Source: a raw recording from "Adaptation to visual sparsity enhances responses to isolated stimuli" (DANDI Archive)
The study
The authors image genetically targeted motion-vision neurons in the optic lobe of living, head-fixed Drosophila by two-photon microscopy while the fly views light and dark patterns. They ask whether and how responses depend on stimulus sparsity, that is, whether contrast changes are rare and isolated or dense. The optic lobe is built of repeating columns; neighbouring columns serve neighbouring points of the visual field.

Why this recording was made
It is one of many, covering several cell types. Here Mi1 neurons (ON-pathway medulla cells) express GCaMP6f (R19F01 driver; brighter = more calcium) in a 2-7-day-old female. Top: fluorescence. Bottom: change from each pixel's clip median (grey none, white brighter, black dimmer). One optical plane; one minute (0-59.69 s, 195 frames, about 0.31 s each) starting 1.7 min into a 6 min recording. Each frame averages 4 raw frames, so faster changes are blurred. Times assume 13 raw frames/s; the file also carries a conflicting rate of 3. Background subtracted, smoothed, fixed contrast. Stimulus identity and times are not recorded. Speckle is photon noise; paired black and white edges may be tissue motion; faint stripes may be stray stimulus light. No scale; the view may be rotated or mirrored. The excerpt was not chosen for its content and may be uneventful.

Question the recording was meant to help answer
Does calcium in Mi1 neurons change during visual stimulation, where, when and in which direction?

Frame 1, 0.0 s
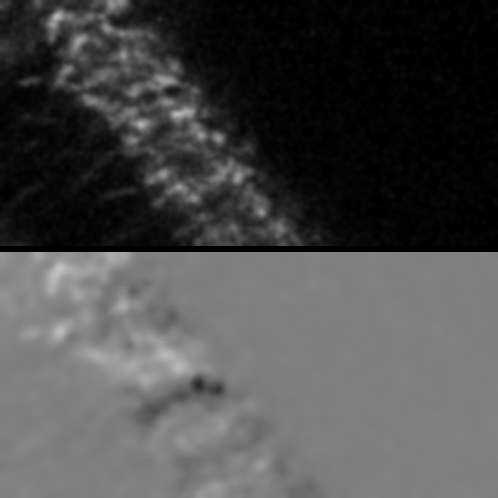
Mi1 neurons repeat once per column across the medulla, so together they map the visual field point by point. From other work, light reduces glutamate release from the lamina neuron L1, so Mi1 is freed from inhibition, depolarises and excites the direction-selective T4 cells; the glutamate-gated chloride channel GluClα is central, but GABA acting through Rdl also helps make Mi1 an ON cell (PMC6845231). Driving L1, as darkness does, lowers Mi1 calcium (PMC6079023). Here GCaMP6f reports that calcium in a dense band of Mi1 arbors, whose patchy texture probably reflects neighbouring columns and layered branches. Faint, thin processes beside the band are probably neurites linking this neuropil to other layers. The experiment asks whether calcium in these columns follows light and dark patterns, and whether sparse and dense contrast changes matter differently.

The Mi1 population is already in an uneven state. A narrow strip of arbors crossing the band's depth is below its clip median, most strongly at two spots near one edge, while arbors toward one end are mostly above theirs. A strip running along the columnar axis fits one or a few columns being less active than their neighbours, perhaps because their point in space is darker. The spots are still bright arbors in the raw signal, and the median covers the whole minute, so low here means lower than usual, not silent. Tissue displacement could contribute, and a single frame cannot show whether calcium is rising or falling.

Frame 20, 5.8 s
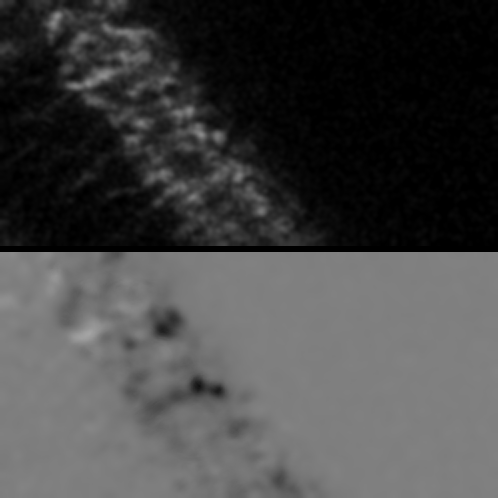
Small groups of Mi1 columns gain and lose calcium within about a second, and then most of the population sinks together. The two spots and their thin strip, slightly low at first, rise about a third above their usual level at 1.5 s, together with columns at the far end beyond them. They fall back by about 3 s and rise again by 30-40% from 3.7 to 4.3 s, with the far columns partly joining. The spots stay in place while their brightness changes, which favours calcium over displacement, and the spots and strip change together across the band's depth, as expected if they belong to one Mi1 cell or column.

At 4.9 s columns just beyond the spots rise about 25% at one edge of the band while most others are at or below their usual level, then fall back by 5.8 s. A cluster at the same edge as the spots, but toward the opposite end, sinks in steps, and by 5.8 s most of the imaged band is low with it. The local rises probably reflect bright elements in single receptive fields, whereas the shared fall fits darker input or a change in behavioural state. Without stimulus times, spontaneous fluctuation remains possible.

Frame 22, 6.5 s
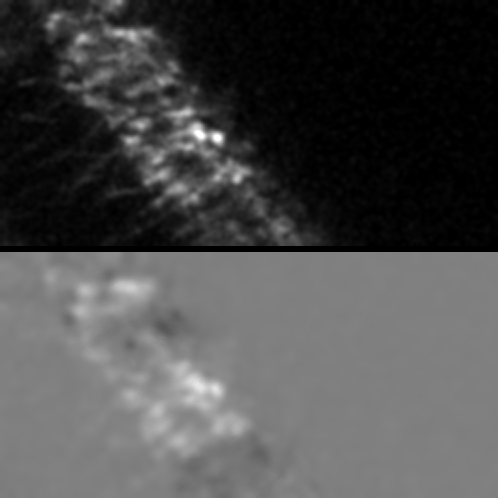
Calcium rises sharply in the marked column and in several other Mi1 groups, the strongest local response so far. At 6.2 s most of the band is still low, while the two spots have just returned to their usual level. By 6.5 s the spots and their strip are about 80-90% above it, neighbouring columns have risen by about a quarter, and a separate group toward the other end has risen too. The increase spans the band's depth, as expected if whole Mi1 cells depolarise.

Brightening in several parts of the visual field would probably do this, by releasing these columns from L1's glutamatergic inhibition at once. About half of the imaged band is raised. The edge cluster recovers only to near its usual level and the far columns change little, so the response remains selective.

Columns beside the strip are already recovering by 6.2 s, hinting at a passing edge, but two frames cannot establish a sweep. A slight tissue shift may contribute, yet the rise is too strong and one-signed to be displacement alone. A change in behavioural state remains possible.

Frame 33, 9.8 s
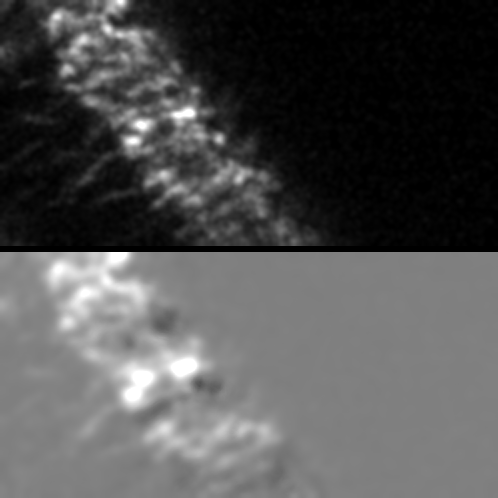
The marked column's peak is brief, and a much larger response then spreads through nearly the whole imaged Mi1 population. The two spots lose most of their 6.5 s peak by 7.1 s but stay about 20-50% above their usual level until 9.2 s, while the rest of the band is mixed at 7.7-8.0 s and the edge cluster is slightly low. The fast partial fall fits dimmer input or adaptation; in other work Mi1 calcium peaks at light onset and settles to a plateau (PMC13211874).

From 8.3 to 8.6 s calcium roughly doubles at the extreme end of the band, and by 8.9 s most columns are raised. By 9.8 s the strip beside the marked spots jumps from about 40% to about 90-100% above its usual level, at both edges of the band at once. A process continuing from one edge also brightens, so these are probably arbors in different layers of the same Mi1 cell or cells.

The spots remain only slightly raised beside this strip. Widespread brightening, strongest in some receptive fields, would explain a shared rise with such uneven strength; arousal could add to it.

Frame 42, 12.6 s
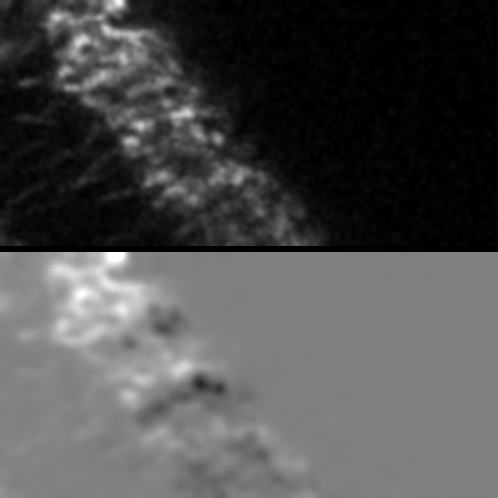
The Mi1 response peaks across almost the whole imaged band and then ends column by column. At 10.2 s about nine tenths of the band is raised and calcium signal averages about two thirds above its usual level, the largest response so far. The strip beside the spots stays near its peak, roughly doubled at both edges, from 9.8 to 11.1 s, declines through 11.4-12.0 s and is only about a quarter raised by 12.6 s. The adjoining process fades with it, supporting the idea that they belong to the same cell or cells. A plateau this long probably needs lasting or repeated bright input; its graded end fits darkening, with L1 inhibition restored, though adaptation could contribute.

The edge cluster joins from 10.2 s, peaks at 11.1 s at nearly twice its usual level and is back near that level by 12.3 s. The marked spots take little part: they are raised by about a third at 10.2-10.5 s and then sit close to their usual level.

Columns toward the extreme end remain about twice as bright as usual at 12.6 s, and the extreme end itself fades by 11.7-12.0 s and rises again. Neighbouring parts of the map therefore probably receive different contrast.

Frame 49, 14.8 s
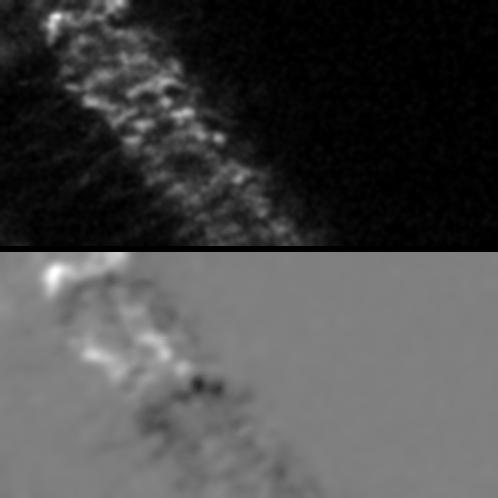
Calcium drains from the Mi1 columns that had stayed elevated, and activity then moves to a different set of columns. The group toward the extreme end holds roughly twice its usual signal to 13.2 s, weakens at 13.5 s and is close to its usual level by 14.2-14.8 s. Faint processes beside it dim too, so they probably belong to the same cells. Darkening or adaptation could end the response.

By 14.8 s arbors at the extreme end brighten again, and a strip between the faded group and the marked spots rises by about 45%, both at one edge and deeper in the band, as expected of layered branches of the same columns.

The marked spots and their thin strip rise only briefly, at 13.2-13.5 s and again at 14.2 s, and are slightly low by 14.8 s. Columns just beyond them rise at 12.9-13.2 s and then sink by about a third in part of the band. Raised and lowered columns side by side probably reflect light and dark elements in neighbouring receptive fields. Slight displacement may sharpen some borders.

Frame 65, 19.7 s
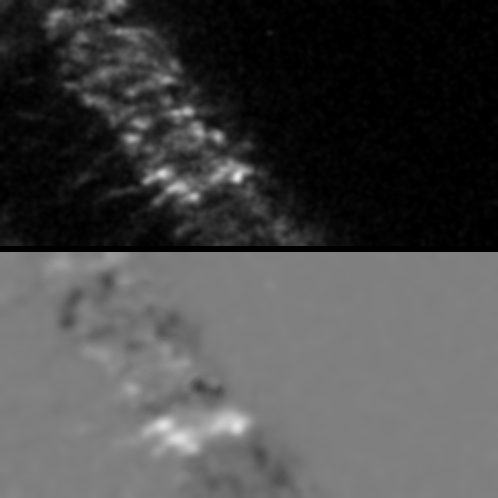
Calcium surges in a localised group of Mi1 columns by 19.7 s, after two troughs shared by most of the population. At 15.7 s more than nine tenths of the band is low, and only the extreme end, active until 15.4 s, is as late as that to lose its signal. From 16.3 to 16.9 s the strip right next to the marked spots rises by about 30% at both edges of the band while the spots fall by a similar amount; the strip is back to its usual level by 17.5 s. By 18.8 s most of the population is low again, consistent with little bright input.

Within the next 0.9 s, columns just beyond the spots go from low to about 50% raised. Both edges of the band and an adjoining process brighten together, probably because arbors in several layers of the same Mi1 cells depolarise. A local bright element relieving L1 inhibition would explain this.

The marked spots are mostly low in this interval, with a brief rise at 17.5 s, and only regain their usual level as the neighbouring group surges, so activity on either side does not simply spread into them. The quiet gap also argues against one continuous sweep.

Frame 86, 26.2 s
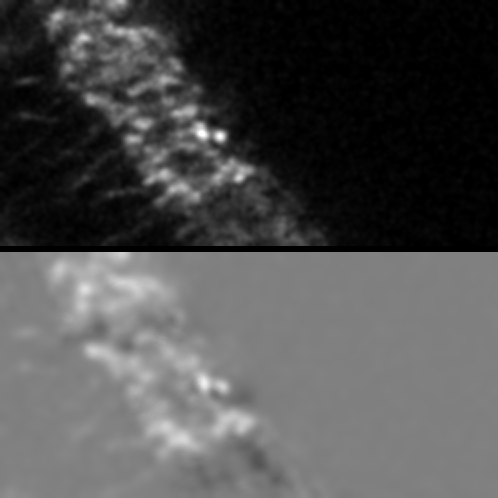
Calcium jumps across most of the imaged Mi1 columns by 26.2 s, after several seconds in which small groups took turns. The group active at 19.7 s is much weaker by 20.9 s, while columns farther toward the extreme end, beyond the strip, rise by about half at 20.0-20.6 s and then fade. By 22.8-23.1 s most of the band is low, the marked spots deeply so.

The marked column then activates strongly: the spots and their thin strip rise by 23.7 s and stay 30-85% above their usual level to 24.9 s, joined by the group beyond them, while columns toward the extreme end are still low. Both probably received a bright element. By 25.5 s the spots have fallen about a quarter below their usual level, just as the group beyond them brightens at one edge of the band. By 26.2 s the spots are again among the brightest arbors and nearly four fifths of the band is raised, including columns toward the extreme end and some thin processes.

As at 10.2 s, widespread brightening probably relieved L1 inhibition in many columns together. The far columns stay near their usual level, which argues against a uniform change. A behavioural-state change or slight tissue movement could contribute.

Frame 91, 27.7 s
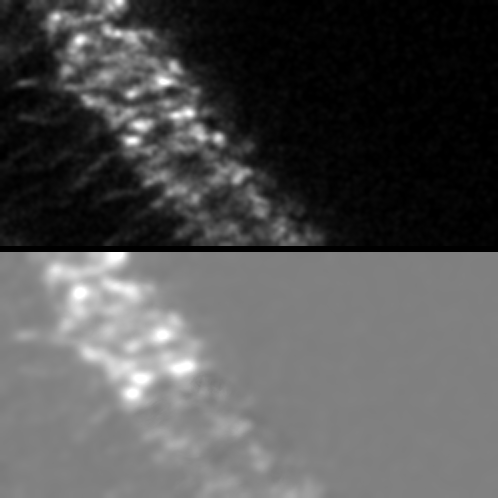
The broad Mi1 response grows until essentially the whole imaged band is raised, although individual columns leave and rejoin it on their own schedules. The marked spots lose most of their peak by 26.8 s, stay only 10-20% above their usual level to 27.4 s and rise again by 27.7 s. The strip right beside them peaks at 26.5 s, falls to its usual level by 27.1 s, then rises by 57-79% at both edges of the band by 27.7 s. This repeat supports layered arbors of the same Mi1 cells being driven by a second local brightening, with L1 inhibition relieved twice.

The group just beyond the spots holds its calcium until 27.1 s, then fades by about half, while the far columns go from slightly low to clearly raised. Columns toward the opposite end remain raised throughout; the extreme end itself peaks around 27.1 s, probably under sustained or repeated bright input. At 27.7 s the signal averages about 55% above usual, close to the peak at 10.2 s. The different time courses make a uniform flash or arousal change alone unlikely, but a rise shared by every group suggests a common drive as well.

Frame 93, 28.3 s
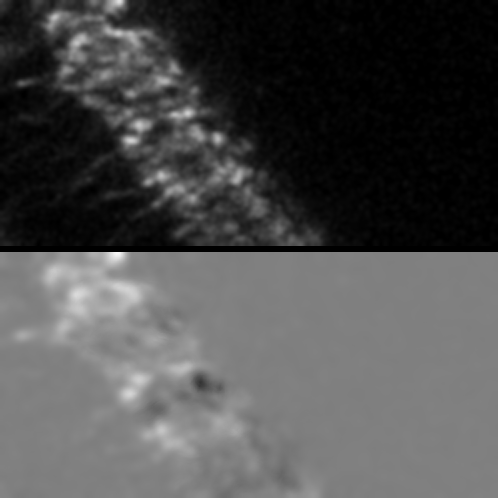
Calcium stays raised everywhere in the imaged Mi1 population at 28.0 s and then falls across most of it within about 0.3 s. Columns between the strip beside the marked spots and the extreme end are first to go: they are dimmer at 28.0 s and back to their usual level by 28.3 s. The strip itself stays strong at 28.0 s, then loses much of its signal at both edges of the band together, as expected of layered arbors of the same cells. The extreme end and the columns near it keep more of their calcium. Darkening, which would restore L1 inhibition, or adaptation could explain the fall; GCaMP6f decay probably makes it look slower than the voltage change.

The marked spots and their thin strip are about 40% raised at 28.0 s and drop to near their usual level by 28.3 s, again together. The columns just beyond them keep a modest rise at one edge while the rest falls, so their receptive field probably stayed brighter. Staggered endings like these argue against a uniform loss of light or photobleaching.

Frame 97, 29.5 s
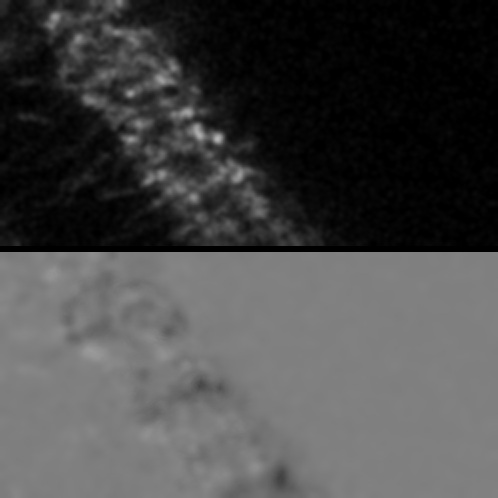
Calcium now drains from almost the whole Mi1 population, including the extreme end that had held out longest. Those columns weaken by 28.6 s, are close to their usual level at 28.9 s and have reached it by 29.2 s; a process beside them fades in step, as if part of the same cells. The rise that lingered just beyond the marked spots is gone by 28.9 s. A graded fall over about 0.6 s fits bright input ending, with L1 inhibition restored and GCaMP6f decay blurring the offset, although adaptation remains possible.

The marked spots and their thin strip settle at about their usual level rather than falling further, and they remain among the brightest arbors in the raw signal. Columns between the strip beside the spots and the extreme end dip about a quarter below their usual level at 28.6-28.9 s and then recover, while the far columns beyond the spots are slightly low from 28.9 s. Even this quiet state is therefore not uniform, as expected if receptive fields across the map see different contrast.

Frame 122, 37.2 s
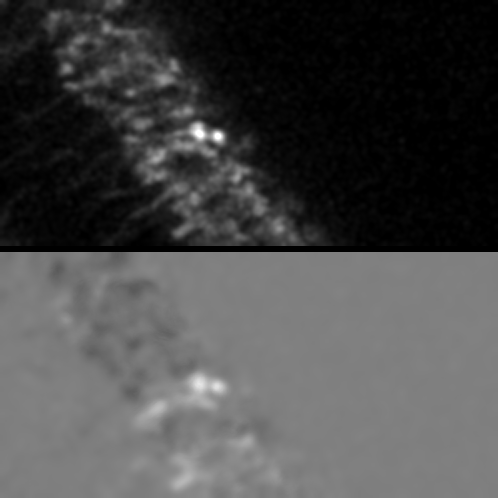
Small groups of Mi1 columns take turns at low activity, and then the imaged plane itself probably shifts. At 30.8 s much of the band is low. Middle columns toward the extreme end rise by up to about half around 32.3 s, and by 33.2 s columns closer to that end are raised while the strip beside the marked spots and the spots themselves are low. Bright input probably reached those receptive fields and not these.

Between about 34.2 and 35.1 s the spots and their line to the opposite edge become much brighter relative to the strip beside them, some other arbors appear and others weaken, and the pattern of thin processes beside the band changes as the tissue moves slightly sideways. The new pattern persists to 37.2 s, so a change in sampling depth explains it better than a calcium rise: the lit column is mostly an arbor that came into better focus. Any response of the marked column hidden in this step cannot be separated from it.

Brightness before and after the step is therefore not directly comparable. Columns toward the extreme end do lose calcium from 35.4 to 37.2 s, because they dim with no further change in the pattern of arbors, while the marked column stays fairly steady.

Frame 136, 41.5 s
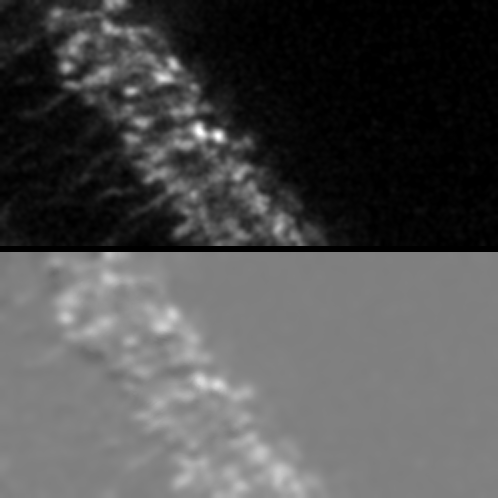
Most Mi1 columns first dim, then gain calcium nearly together in a modest, widespread response. At 37.8 s almost three quarters of the band is below its usual level in this plane, most clearly toward the extreme end. By 39.1-39.4 s columns at the extreme end, the strip beside the marked spots and the far columns are up by roughly 10-30%, and they subside again by 40.3 s.

Between 40.6 and 40.9 s calcium then rises in nearly every group within one frame, most strongly just beyond the spots, and at 41.5 s about 85% of the band is raised, on average by about a fifth. The marked column takes little part: it is about 30% low at 38.5 s, returns to its usual level by 40.3 s and is at most about 10% raised afterwards. Its brightness against its neighbours now mostly reflects which arbors are in focus.

A rise this synchronous suggests widespread brightening, releasing many columns from L1 inhibition at once, or a shared change such as arousal; it does not look like an edge passing from column to column. It is broad but much weaker than the responses at 10.2 and 27.7 s. Tissue movement or focus could still contribute to its size.

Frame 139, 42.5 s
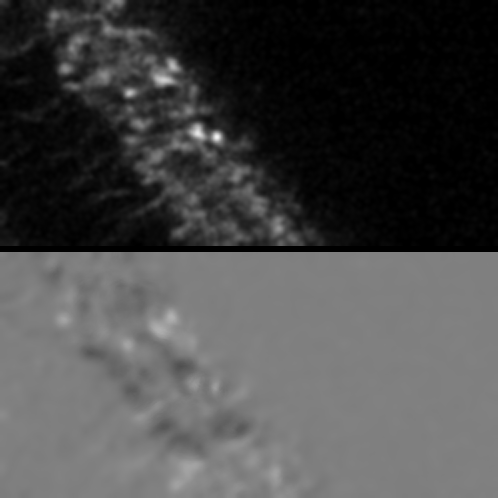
The widespread Mi1 response collapses within about 0.7 s, mostly in a single step. At 41.8 s three quarters of the band is still raised; the strip beside the marked spots has lost about two thirds of its rise, while the marked column is at its small peak. This may mean the strip's receptive fields darkened first, but one frame cannot establish an order. By 42.2 s calcium signal has dropped in nearly every group, and by 42.5 s about half of the band is 10% or more below its usual level.

The marked column falls with the rest, to about 20% below its usual level, and the columns just beyond it fall as far. The edge cluster and the extreme end stay close to usual. The spots still look bright against their neighbours only because this plane favours their arbors.

Darkening across much of the visual field, restoring L1 inhibition, is the most likely cause of so shared a fall. Adaptation or a change in behavioural state could contribute, and GCaMP6f decay blurs the offset. Narrow paired edges at the spots suggest slight tissue movement, but the raw signal dims broadly too.

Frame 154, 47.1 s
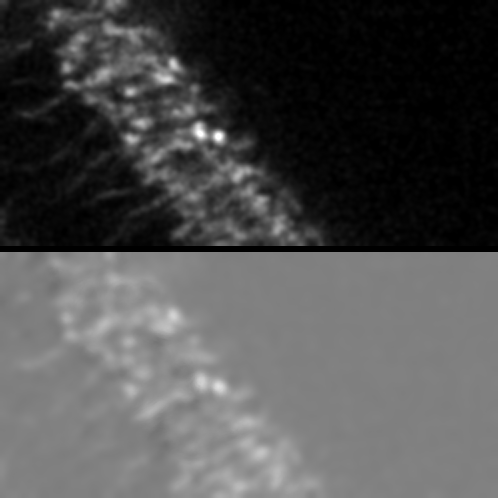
Mi1 calcium stays mostly low for about three seconds, and then a rise beginning near the marked column becomes widespread. From 42.5 to 45.2 s nearly all columns, the marked one included, sit at or below their usual level, except for a single-frame rise at 44.6 s in the edge cluster, the extreme end and the middle columns. At 45.2 s almost nine tenths of the band is low.

By 45.5 s the spots and their strip to the opposite edge have moved from about 15% below to 5-10% above their usual level, while columns toward the extreme end are still about 30% low. The strip beside them joins at 45.8-46.2 s. The spots and the opposite line changing together again fits one Mi1 cell or column, and a small bright element in its receptive field could start such a local rise, but the change is modest.

At 46.2 s columns just beyond the spots are still low; by 46.8 s most groups are raised, and at 47.1 s about three quarters of the band is, most strongly in the strip and middle columns and least in the marked column. Widespread brightening probably relieved L1 inhibition in many columns; arousal or a slight focus shift could add to it.

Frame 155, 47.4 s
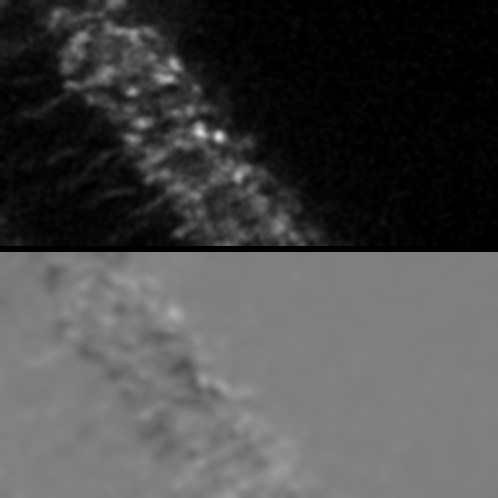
The widespread Mi1 response ends almost as soon as it appears, with calcium signal dropping across most columns within a single 0.3 s frame. The marked column ends lowest: its spots and the line at the opposite edge both fall to about 25% below their usual level, again together, as expected of one Mi1 cell or column. The strip beside the spots loses most of its rise and settles at or slightly below usual, the edge cluster falls slightly below its own, and the extreme end loses nearly all of its rise. Arbors that still look bright against their neighbours are mostly those this plane favours.

Bright input ending in many receptive fields at once, restoring L1 inhibition, would explain this shared fall better than a local element moving away; a change in behavioural state is also possible.

Sideways tissue movement between these two frames is no larger than usual, so it is unlikely to account for the drop, and the raw signal dims broadly. A brief focus change could still exaggerate both this fall and the preceding rise.

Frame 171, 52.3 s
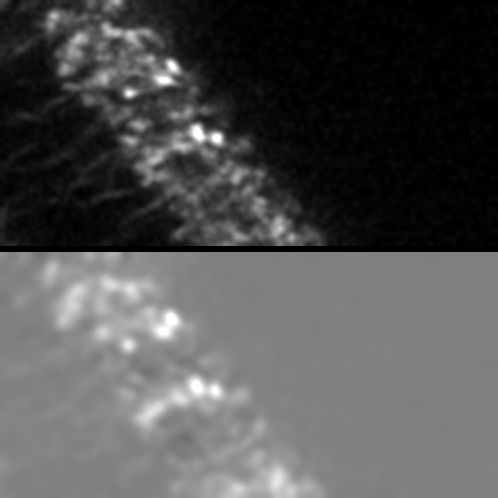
Mi1 activity dips and rebuilds twice, ending in a response that covers most of the imaged columns. At 47.7-48.6 s columns just beyond the marked spots are raised by up to 40% at one edge of the band, while the marked column is near its usual level. At 48.9 s and again at 50.2 s most of the band is low, the marked column among the lowest.

By 50.5 s the marked column is recovering and by 50.8 s about 60% of the band is raised, including columns toward the extreme end and the edge cluster, while the strip beside the spots is not. Nearly everything falls again by 51.7 s. By 52.3 s almost nine tenths of the band is raised, by about half toward the extreme end, in the edge cluster and at the extreme end itself, and less in the marked column.

This shared dip and return suggests two bright phases about 1.5 s apart, each relieving L1 inhibition widely. Arousal or a focus shift could modulate the overall level, but neither readily explains the strip beside the spots, which is at or below its usual level from 48.9 to 52.0 s, deepest at 50.2 s, and rises only at 52.3 s. Darkness in its receptive fields, perhaps with surround antagonism, is more likely.

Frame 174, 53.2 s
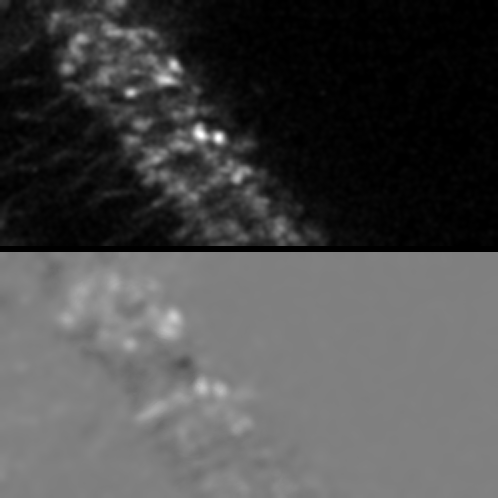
The broad Mi1 response holds for another 0.6 s and then ends across most columns at once. The edge cluster weakens steadily from 52.6 s, but most other groups stay raised, and at 52.9 s more than nine tenths of the band is above its usual level. By then columns just beyond the marked spots have joined, rising by 25-40% at both edges of the band. A local brightening reaching their receptive fields, relieving L1 inhibition, would explain this late rise better than a shared arousal change.

By 53.2 s the average signal is back at its usual level. The marked column and its line to the opposite edge fall to their usual level together, the strip beside the spots drops slightly below its own, and the far columns fall furthest. Columns toward the extreme end, the edge cluster and one edge just beyond the spots keep a small rise. Darkening or adaptation, blurred by GCaMP6f decay, could produce this fall; its shared timing favours a widespread loss of bright input or a state change over separate local events.

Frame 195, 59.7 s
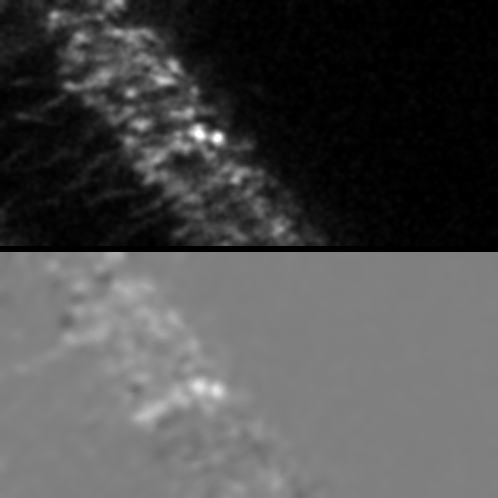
Mi1 calcium rises and falls in repeated shared pulses, with the marked column a little above its usual level in most of them. Most of the band is low at 53.5-54.2 s, including the strip beside the spots, and nine tenths of it is raised at 54.5 s. Smaller shared rises follow at 56.3, 57.5-57.8 and 59.1-59.4 s, with dips around 56.0 and 58.5 s. The spacing of about 1.5-2 s suggests repeated bright phases, but there are too few to call a rhythm.

The spots rise by only 10-20% and the line at the opposite edge by 25-40%, together each time, as expected of one Mi1 cell or column. They fade at 56.0 s and are at or below usual at 58.2-58.5 s. The strip beside the spots shares the rise from 54.5 to 55.1 s, is low at 56.0 s and rises again at 59.4 s with columns toward the extreme end. Columns just beyond the spots go the other way at 56.6-56.9 s, low at one edge while the marked column is raised. Dimmer input or a state change could cause the shared dips, with local contrast adding these differences.

Over the minute, Mi1 calcium rose and fell both together and column by column, but without stimulus times its link to contrast remains inferred.

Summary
Mi1 neurons repeat once per medulla column, so their arbors map visual space. From other work, light reduces L1 glutamate release and so frees Mi1 from inhibition, through GluClα with help from GABA receptors (PMC6845231); Mi1 depolarises, its calcium rises and it excites T4.

Here GCaMP6f showed two kinds of activity. Many columns rose together, most strongly at 9.8-11.1 s and 26.2-28.0 s, when nearly the whole band was raised and the signal averaged up to about two thirds above usual. Weaker shared rises came at 41.5, 47.1, 52.3 and 54.5 s, and shared troughs at 15.7, 18.8 and 45.2 s. Small groups also rose separately: the marked column at 6.5 and 24.6 s, the strip beside it at 16.6 s, columns beyond it at 19.7 s. The two spots and the line at the band's opposite edge changed together throughout, probably as arbors of one Mi1 cell or column. At about 34.5 s the imaged plane probably shifted, so brightness before and after is not comparable.

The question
The movie answers this partly. Mi1 calcium clearly changes, in both directions, in individual columns and across much of the population. At 6.5 s the marked column is strongly raised; at 15.7 s nearly all columns are low; at 19.7 s only a group beyond the spots is high; at 28.0 s every part of the band is raised. Opposite changes in neighbours make movement or arousal alone unlikely. Whether visual stimulation causes the changes cannot be shown without stimulus times, so neither ON preference nor any effect of sparsity can be tested. The marked column's lasting brightness after 34.5 s is probably a change of focus, not of calcium. "Below usual" does not necessarily mean inhibited.

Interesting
1. Two broad responses (peaks at 10.2 and 27.7 s) last for seconds and end column by column. This could be sustained bright input, or a state change on top of local input. I am confident of the pattern, not its cause. Recording stimulus and walking together, and in darkness, would separate these.

2. Adjacent columns sometimes oppose each other: at 16.6 s a strip rises by about 30% while the marked column falls as much, and at 25.5 s one edge of the group beyond it rises while the marked column falls. This could reflect contrast edges or surround antagonism. I am confident of the pattern, unsure of the mechanism. Receptive-field mapping, then spots of increasing size with and without blocking candidate inhibitory inputs, would test it.

3. Late in the clip shared rises recur every 1.5-2 s (50.8-59.4 s), weaker than the early responses. They could follow full-field luminance or behavioural state, and the new plane or a changed stimulus could explain their size. I am moderately sure they are shared. Repeated identical stimuli, with a second, calcium-insensitive fluorophore to track focus, would distinguish these.

